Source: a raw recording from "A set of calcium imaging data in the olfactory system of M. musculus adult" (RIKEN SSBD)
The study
The authors use in vivo two-photon GCaMP imaging in adult mice at several stages of the olfactory system (sensory neuron cell bodies, their axon terminals in glomeruli, and mitral/tufted cells) to compare activity during nasal airflow with activity during odors at several dilutions.

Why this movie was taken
It is one trial of a series that also includes increased nasal airflow without odor. The odor here is amyl acetate 1:2000 (inferred from the file label). The field is olfactory bulb glomeruli; the labelled structures are inferred to be mitral/tufted cell dendrites. GCaMP (variant not recorded) brightens when calcium rises. Artificial sniffing, one cycle per 0.6 s, is inferred. Both panels show the same 441 x 24 µm strip: top, fluorescence in gray; bottom, dF/F against the mean of 36-41 s (black no change, red +30%, yellow +80%, white +150% or more, blue -25%, cyan -50%; 4 µm blur, detector offset not subtracted). Frames are 0.102 s apart, each the mean of 3 scans, from 36.0 to 63.9 s of a 70 s recording. Stimulus times were not recorded; onset near 43 s is inferred from sampled trials of the series. The offset time is unknown. There is no motion or bleaching correction, and the narrow strip shows only part of the tissue.

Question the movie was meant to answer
Does glomerular calcium change around the odor presentation, and if so where, in which direction and with what time course?

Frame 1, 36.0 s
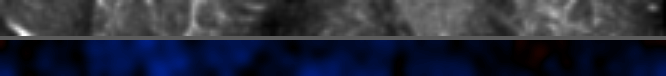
Each glomerulus of the olfactory bulb is a ball of neuropil where axons of sensory neurons sharing one odorant receptor release glutamate onto the apical tufts of mitral and tufted cells. Periglomerular and short-axon cells shape that transfer, largely by inhibition, within and between glomeruli. The GCaMP here probably sits in mitral/tufted dendrites, so its brightness reports calcium entering through synaptic receptors and voltage-gated channels as these output neurons are driven. Airflow itself can also excite sensory neurons, many of which respond to mechanical stimulation in other studies, so the trial asks what amyl acetate adds to, or takes from, activity already paced by artificial sniffing.

The strip crosses several patches of dendritic neuropil, some finely textured and one more uniform, separated by dim gaps that are probably interglomerular tissue or vessels. Bright processes curve around dark round profiles, perhaps unlabelled cells or vessels in cross-section.

The dendrites are at rest before the inferred odor onset. Calcium lies slightly below the pre-odor mean across much of the strip, most clearly in the textured neuropil toward one end, with only a tiny spot above it. This could be a low point between sniffs or a slower spontaneous fluctuation; one frame cannot distinguish them.

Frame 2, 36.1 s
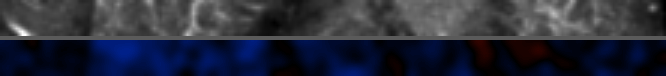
The mitral/tufted dendrites stay in their resting state, with no calcium event that stands out from frame-to-frame fluctuation. Calcium in the finely textured neuropil toward one end remains modestly below the pre-odor mean and dips a little further in one patch, while small spots in the branching neuropil near the other end sit slightly above it. These differences are weak and patchy, and none fills a whole glomerulus, as might be expected if a shared sensory input were driving all its tufts together; photon noise or slight tissue movement could produce them.

The interval covers only about a sixth of the inferred sniff cycle, and GCaMP typically takes several times longer than this to decay, so calcium left from earlier activity would fade little here. The persistence of the low signal in the textured neuropil makes single-frame noise a less likely explanation there, but a sniff trough and a slower lull both remain possible.

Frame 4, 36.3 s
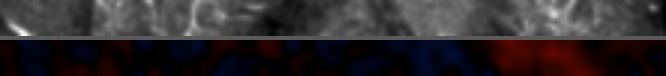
The mitral/tufted dendrites of the branching neuropil are gaining calcium together, well before the inferred odor onset. Over about 0.2 s, scattered spots there merge into one patch roughly 5-10% above the pre-odor mean, reaching into its dim margin. My earlier suggestion that noise or movement could explain those spots now looks less likely, because they grew steadily while the processes barely shifted.

The textured neuropil recovers over the same interval, from modestly below the mean to about the mean, whereas the uniform patch between them stays level or slightly low. Uneven timing or strength suggests local input to separate glomeruli rather than a change in overall brightness. An inhalation that excites airflow-sensitive sensory neurons could drive this; in other studies, dendritic glutamate release and gap junctions synchronise the tufts within a glomerulus. A spontaneous burst remains possible until the rise recurs with the 0.6 s cycle.

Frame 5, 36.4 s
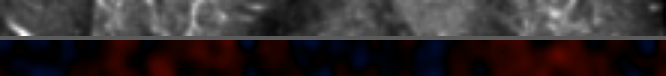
The mitral/tufted dendrites of the textured neuropil now rise slightly above the pre-odor mean, by about 3% on average and 6% in patches, continuing their recovery from the earlier low. The branching neuropil holds about 5% above its mean and has stopped climbing. The uniform patch between them is still near or slightly below the mean, apart from a weak gain at its edge facing the branching neuropil.

Two separate regions are therefore modestly elevated, with the branching one reaching its crest about 0.1 s ahead of the textured one. A shared drive such as inhalation could reach glomeruli with different latencies and strengths, since their receptors and sensory axons differ, but so could independent spontaneous input. Recurrence at the 0.6 s sniff cycle remains the test.

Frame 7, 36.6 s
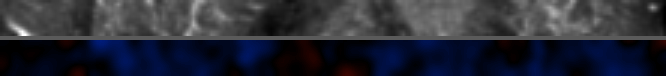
The mitral/tufted dendrites fall back below their pre-odor mean together. Over about 0.2 s, the textured neuropil drops from about 3% above to 5% below, and the branching neuropil from about 5% above to 4% below. The uniform patch, which had not shared the earlier rise, also sinks slightly. Only the dim tissue between patches holds small positive spots, where few photons make dF/F unreliable.

The low state resembles the one at 36.0 s, one inferred sniff cycle earlier. That fits a trough between inhalations, when airflow-driven glutamate release would wane, clearance would outpace calcium entry, and periglomerular inhibition could limit it further. One repeat does not establish a rhythm, however. The processes stay in place in the image plane as the signal falls, although a shift in depth with breathing or pulse cannot be seen directly.

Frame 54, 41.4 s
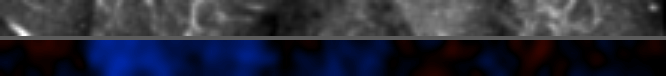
The mitral/tufted dendrites have kept time with the inferred sniff cycle for nearly 5 s, with no sustained rise or loss of calcium across the strip. The textured neuropil crests about every 0.6 s by roughly 5-10%, and the branching neuropil does so by a similar amount. This is the recurrence that the earlier rise needed, so airflow-driven glutamate release is now the likeliest source.

The glomeruli are not equally or simultaneously driven. The uniform patch and the patch at the far end of the textured neuropil barely follow the rhythm, and the branching neuropil leads the textured one by about 0.05 s. In the latest cycle the branching neuropil climbs from about 11% below the mean to 8% above it between 40.9 and 41.2 s, then returns near baseline as the textured neuropil drops to about 10% below. Different receptors and axons could give glomeruli such different strengths and latencies. Movement with breathing is a weaker explanation, because the brightest processes and the dim neuropil within a glomerulus rise and fall together without shifting.

An odor response will have to outlast or exceed these swings.

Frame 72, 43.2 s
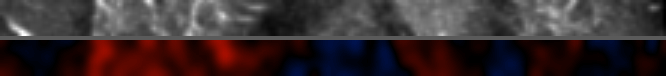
The mitral/tufted dendrites of the textured neuropil gain calcium abruptly at about the inferred odor onset. They go from about 4% below the pre-odor mean to 10% above it, up to 16% in patches, within about 0.1 s, and the gain stops near the border of that region. Amyl acetate reaching sensory neurons that supply this glomerulus could drive such a rise, but so could an inhalation alone: it is hardly larger than the tallest pre-odor crest and comes as the next sniff-linked rise falls due. With only one raised frame, I cannot call it an odor response.

Other regions rose earlier and separately: the uniform patch by about 6-8% at 42.7-42.8 s, then the branching neuropil by about 13% at 43.0 s. The branching region is back near its mean by 43.2 s. That peak is slightly above its usual sniff-linked crest and falls at the usual time in its cycle, so airflow-driven release followed by clearance is enough to explain it. Staggered peaks within one sniff fit the different glomerular latencies already seen. Persistence of the textured gain through the next sniffs would favor odor drive.

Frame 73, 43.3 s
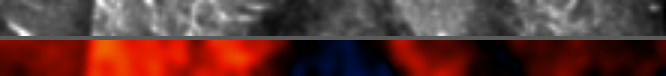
The mitral/tufted dendrites of the textured neuropil continue to gain calcium for a second frame, rising from about 10% to 30% above the pre-odor mean and to 40% in patches. The rise now fills nearly the whole region up to its sharp border, and the fine processes brighten in place. It is three times the largest pre-odor crest, so movement alone is a weaker explanation, and its timing fits amyl acetate exciting the sensory axons of this glomerulus. Glutamate release would then open synaptic receptors and voltage-gated channels across many tufts, with calcium entry outpacing clearance.

The uniform patch and the patch beyond the textured border each reach about 16%. For the latter, which hardly followed the sniff before, this is already far outside its earlier range. The branching neuropil gains only about 8%, within its usual swing, and the dim patch between the textured and uniform regions stays slightly below its mean, so the gain is selective. That dip is too small to call inhibition. A strong inhalation could still produce this pattern, so persistence over the coming sniffs remains the test.

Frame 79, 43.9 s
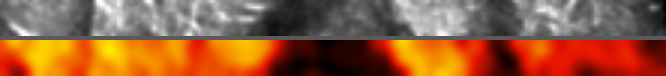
The mitral/tufted dendrites are now responding across several glomeruli, each with its own time course, which fits amyl acetate exciting sensory axons that carry different receptors. The patch beyond the textured neuropil's sharp border climbs from about 16% to 90% above the mean by 43.6 s, then eases to about 63%. It is probably a separate glomerulus, since it barely followed the sniff before. The branching neuropil peaks near 60% around 43.6 s and falls to about 30%, while the uniform patch climbs steadily to about 60%.

The textured neuropil reaches about 50% at 43.5 s, sags to about 40%, then rises again to 55% at 43.9 s as the next crest of the 0.6 s cycle approaches. Renewed glutamate release at the next inhalation could explain that. The dim central patch stays near baseline. Structures hold their places, so calcium entry explains these gains better than movement.

Airflow can excite the same glomeruli: in a companion trial with increased airflow instead of this stimulus, they rise at nearly the same time. Yet the patch beyond the border and the branching neuropil reach only about 26-28% there, so amyl acetate probably adds drive to them here.

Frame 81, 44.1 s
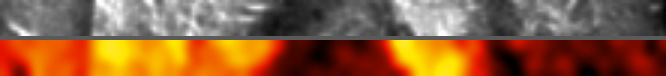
The glomeruli are separating into those still being driven and those already falling. Mitral/tufted dendrites of the textured neuropil rise from about 55% to 63% above the pre-odor mean, near 77% in patches, as the next sniff-linked crest arrives. Those of the uniform patch climb to about 70%, so calcium entry in both still matches or outpaces clearance. The branching neuropil falls steadily from about 30% to 12%, continuing its decline from the 43.6 s peak, and the patch beyond the sharp border eases from about 63% to 46%.

Sensory axons with different receptors probably drive these glomeruli for different durations. In other mice, glutamate signals onto these dendrites can themselves adapt, facilitate or be suppressed over successive inhalations [PMC8059884]. Where calcium falls, glutamate release may have waned after the inhalation, or periglomerular inhibition may be curtailing the tufts; this movie cannot separate them. The opposite trends and stable structures argue against a uniform brightness change, and the smooth falls could be ordinary clearance. The next inhalation will show whether the falling glomeruli are re-excited.

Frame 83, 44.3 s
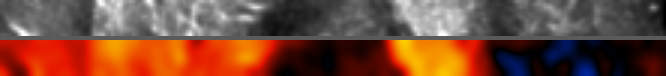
The mitral/tufted dendrites lose calcium signal in every glomerular patch over this 0.2 s, so the responses sag together. The textured neuropil falls from about 63% to 44% above the pre-odor mean, the uniform patch eases less, from about 70% to 60%, and the patch beyond the sharp border declines to about 32%.

The fall comes when the 0.6 s rhythm established before the odor predicts a trough. Glutamate release would wane between inhalations while clearance outpaces calcium entry, so the odor-driven signal is still being paced by the sniff. The textured and uniform patches remain well above baseline. The central patch, which scarcely responds, also slips back from about 10% to 5%, within its usual swing.

Dendrites of the branching neuropil end near their mean, with patches up to about 8% below it. Inhibition from neighbouring active glomeruli, through short-axon and periglomerular cells, could push them there, but the undershoot is no larger than the pre-odor swings, so it is not yet evidence of suppression.

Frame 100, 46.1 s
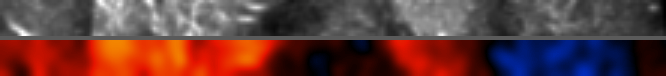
The glomeruli have split into excited and suppressed states. Mitral/tufted dendrites of the branching neuropil, after their brief excitation, stay below the pre-odor mean through every sniff from about 44.4 s, reaching about 20% below it near 45.0 s and swinging between 10% and 16% below in the last cycle. That outlasts the earlier swings, so the undershoot I discounted at 44.3 s now looks like real suppression. Periglomerular and short-axon cells recruited by active glomeruli could be inhibiting these tufts, or their own sensory input may have dropped below its resting, airflow-driven level. In other mice, suppressed calcium in these cells nearly always came with reduced glutamate input [PMC8059884], which favours lost drive. The central patch remains near baseline, which makes general bleaching unlikely, though a local focal shift is not excluded.

The textured neuropil crests once per sniff, at about 63% at 44.7 s, then about 52% at 45.3 and 45.9 s, with troughs near 35-40%, as renewed glutamate release at each inhalation would produce. Its response is sustained. The uniform patch, still near 65% at 44.7 s, has declined to roughly 20-30%, and the patch beyond the sharp border to about 20%, so their drive probably waned through adaptation or inhibition.

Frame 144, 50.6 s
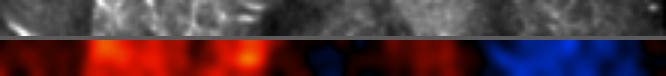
The glomeruli have settled into a weaker version of the same split, with excitation fading while suppression holds. Mitral/tufted dendrites of the textured neuropil now swing between about 17% and 35% above the pre-odor mean, peaking near 50.2 s, dipping near 50.4 s and recovering by 50.6 s. The crests have come every 0.6 s throughout, which fits inhalation-paced glutamate release on a declining plateau. The uniform patch and the patch beyond the sharp border are down to roughly 8-14%; the uniform patch lost most of its remaining excitation between about 47 and 48 s. Sensory neuron adaptation, presynaptic inhibition of their axons or waning odor could all reduce drive.

The textured response also becomes uneven: tufts around a dark round profile fall to about 8% in the trough, while those near the central patch stay at about 25-30%. This region may hold more than one glomerulus, or dendrites with different input.

The branching neuropil has never returned to its mean. It stays about 5-20% below, most deeply between sniffs and least at each crest, near 6% below at 50.2 s. Tonic suppression therefore seems to ride under a surviving airflow-paced input rather than silence it. Sustained inhibition or reduced sensory input could maintain it; slow focal drift remains possible.

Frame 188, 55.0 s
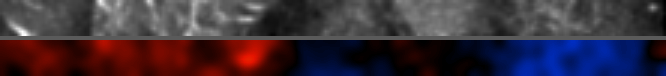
The glomeruli keep losing excitation while suppression persists and may be spreading. Mitral/tufted dendrites of the textured neuropil now fall almost to the pre-odor mean at 54.6 s, regain only about 20% by 54.9-55.0 s, then decline again. Glutamate release at each inhalation probably still drives them, but on a nearly exhausted plateau, through adaptation, presynaptic inhibition or waning odor. In anesthetized mice, loss of glomerular response after a long odor was traced mainly to the sensory neurons in the nose [PMC4585128], which favours adaptation. Tufts beside the central patch keep about 13% in the trough and 25-27% at the crest, when those around the dark profile reach zero, supporting separate input or slower calcium clearance there.

The uniform patch is down to about 5%, whereas the patch beyond the sharp border holds slightly higher, near 6-9%.

The branching neuropil stays about 13-19% below its mean in the latest cycle, with no clear recovery. The central patch, previously near baseline, now sits roughly 5-10% low. Lateral inhibition could be reaching it, but its decline weakens my 46.1 s argument against bleaching, so bleaching or slow focal drift may account for part of both deficits.

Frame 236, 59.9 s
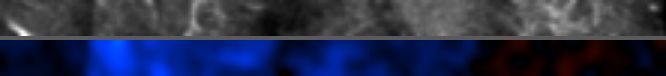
The glomeruli have swapped states, quickly enough to suggest that the stimulus ended near 55.3 s. Mitral/tufted dendrites of the textured neuropil make their last crest at 55.0 s, rise to only about 5% at the next one, and drop below the pre-odor mean from 55.7 s. They have since stayed roughly 10-18% below it throughout the sniff cycle, with patches near 24% just inside the sharp border. Even the tufts beside the central patch, which held their excitation longest, are below it. Sniff-linked swings continue there at about half their pre-odor size, so adapted sensory axons that respond less to airflow, or lasting inhibition of their terminals, fit better than lost labelling.

The branching neuropil escapes suppression about half a second later, going from 17% below its mean at 55.9 s to about the mean by 56.3 s. By 59.9 s it has been swinging from near its mean to 10-13% above it. So abrupt a recovery makes bleaching a poor explanation for its earlier deficit, against my 55.0 s caution. Lateral inhibition lifting as the textured glomerulus falls silent, or returning airflow drive, could explain it. In the companion airflow trial this same region instead sinks further, to about 20-25% below, when the response ends, so the release belongs to this trial rather than to every stimulus offset.

The uniform and central patches sit roughly 5-10% low, perhaps from mild bleaching or broad inhibition. A tilt in focus could mimic part of the swap, though the processes keep their positions.

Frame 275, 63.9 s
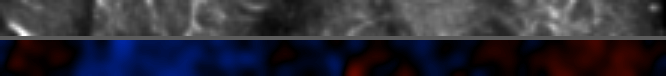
The glomeruli have mostly settled near their pre-odor state, but the textured one has hardly recovered. Its mitral/tufted dendrites remain below the mean throughout the sniff cycle, averaging about 12-13% low over a sniff against about 14% at 59.9 s. The easing from about 15% at 63.7 s to 8% at 63.9 s is the rise of a sniff-linked crest, so it is not yet a lasting recovery. The undershoot has now lasted about 8 s. Slow recovery of adapted sensory axons or lasting presynaptic inhibition would explain that better than a brief afterhyperpolarization. A similar undershoot of about 12% follows increased airflow in the companion trial, so it need not be specific to amyl acetate.

The branching neuropil again swings around its mean with the sniff, between about 10% above and 7% below over the last 2 s, much as before the odor, so its suppression has lifted. The uniform patch was still about 14% low at 63.0 s, then returned close to its mean within about 0.4 s. Bleaching would not reverse, so it cannot explain that deficit.

In the central patch, a gain of about 10% narrows to an oblique band along one process. It resembles that patch's small pre-odor fluctuations, with no in-plane displacement, so a local dendritic event and a slight change of focal depth both remain possible.

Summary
In each olfactory bulb glomerulus, sensory axons sharing one receptor excite mitral/tufted dendrites, while periglomerular and short-axon cells restrain them. Before the odor, calcium in the textured and branching neuropil rose and fell by up to about 10% every 0.6 s, matching the inferred sniff, with the branching neuropil leading by about 0.05 s; the uniform patch and the patch beyond the sharp border barely followed. From 43.2-43.3 s the textured neuropil gained calcium. The patch beyond its border peaked near +90% and the branching neuropil near +60% at 43.6 s, and the uniform patch near +70% at 44.1 s, while the central patch barely changed.

The responses then diverged. The textured neuropil stayed excited, cresting with each sniff, but its crests declined from about 63% at 44.1-44.7 s to 20% at 55.0 s. The branching neuropil crossed below its mean at about 44.3 s and stayed roughly 5-20% low, still modulated by the sniff, until about 56.2 s. The textured neuropil fell below its mean from 55.7 s and was still about 12% low at the end, while the branching neuropil recovered. Differing sensory drive, adaptation and inhibition probably shaped these courses.

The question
The movie answers this clearly for whether, where and in which direction calcium changes, and partly for cause. Calcium rises from 43.2-43.4 s in four of five patches. It then stays raised but declines in the textured neuropil, fades in the uniform patch and the patch beyond the border, and reverses in the branching neuropil to about 0.9 s of excitation and 12 s of suppression, far longer than any pre-odor swing. Both switches imply a stimulus of roughly 12 s.

The companion trial with increased airflow excites the same four patches at nearly the same time, so airflow-sensitive input could supply part of this response. It differs in three ways: the patch beyond the border reaches only about 26%, the textured plateau is less than half as high after the first seconds, and the branching neuropil slides into suppression only after about 45.5 s. Amyl acetate therefore probably adds to airflow drive in some glomeruli and hastens suppression in another. This rests on one trial of each, with stimulus times unrecorded. The percentages are lower bounds because the detector offset was not subtracted, and movement in depth was not measured, although in-plane movement was negligible.

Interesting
1. The branching neuropil switches from excitation to suppression within about 1 s, then recovers over roughly 0.5 s near 56 s, about half a second after the textured neuropil falls silent. With airflow alone its suppression instead deepens when the responses end. I am confident of the sequence, not its mechanism. Delayed inhibition could explain it, but in other mice suppressed calcium in these cells usually came with reduced glutamate input [PMC8059884]. Imaging sensory terminals or glutamate there, or blocking GABA receptors, would separate these; a recorded valve signal would confirm odor offset.

2. The textured neuropil stays 10-18% below its mean for about 8 s after its long excitation, with its sniff-linked swing reduced to about half. Adapted sensory axons or lasting presynaptic inhibition could reduce its airflow drive. A similar undershoot follows airflow alone, so it is probably a general after-effect. I am moderately sure, since focal tilt could contribute. Varying stimulus duration and adding a calcium-insensitive reference dye would test this.

3. Tufts beside the central patch stay raised longer than those around a dark round profile within the same textured neuropil, by about 13% against zero in the trough at 54.6 s, suggesting separate glomeruli or unequal dendritic input. I have low to moderate confidence. Volume imaging with glomerular borders labelled, over repeated trials, would show which.

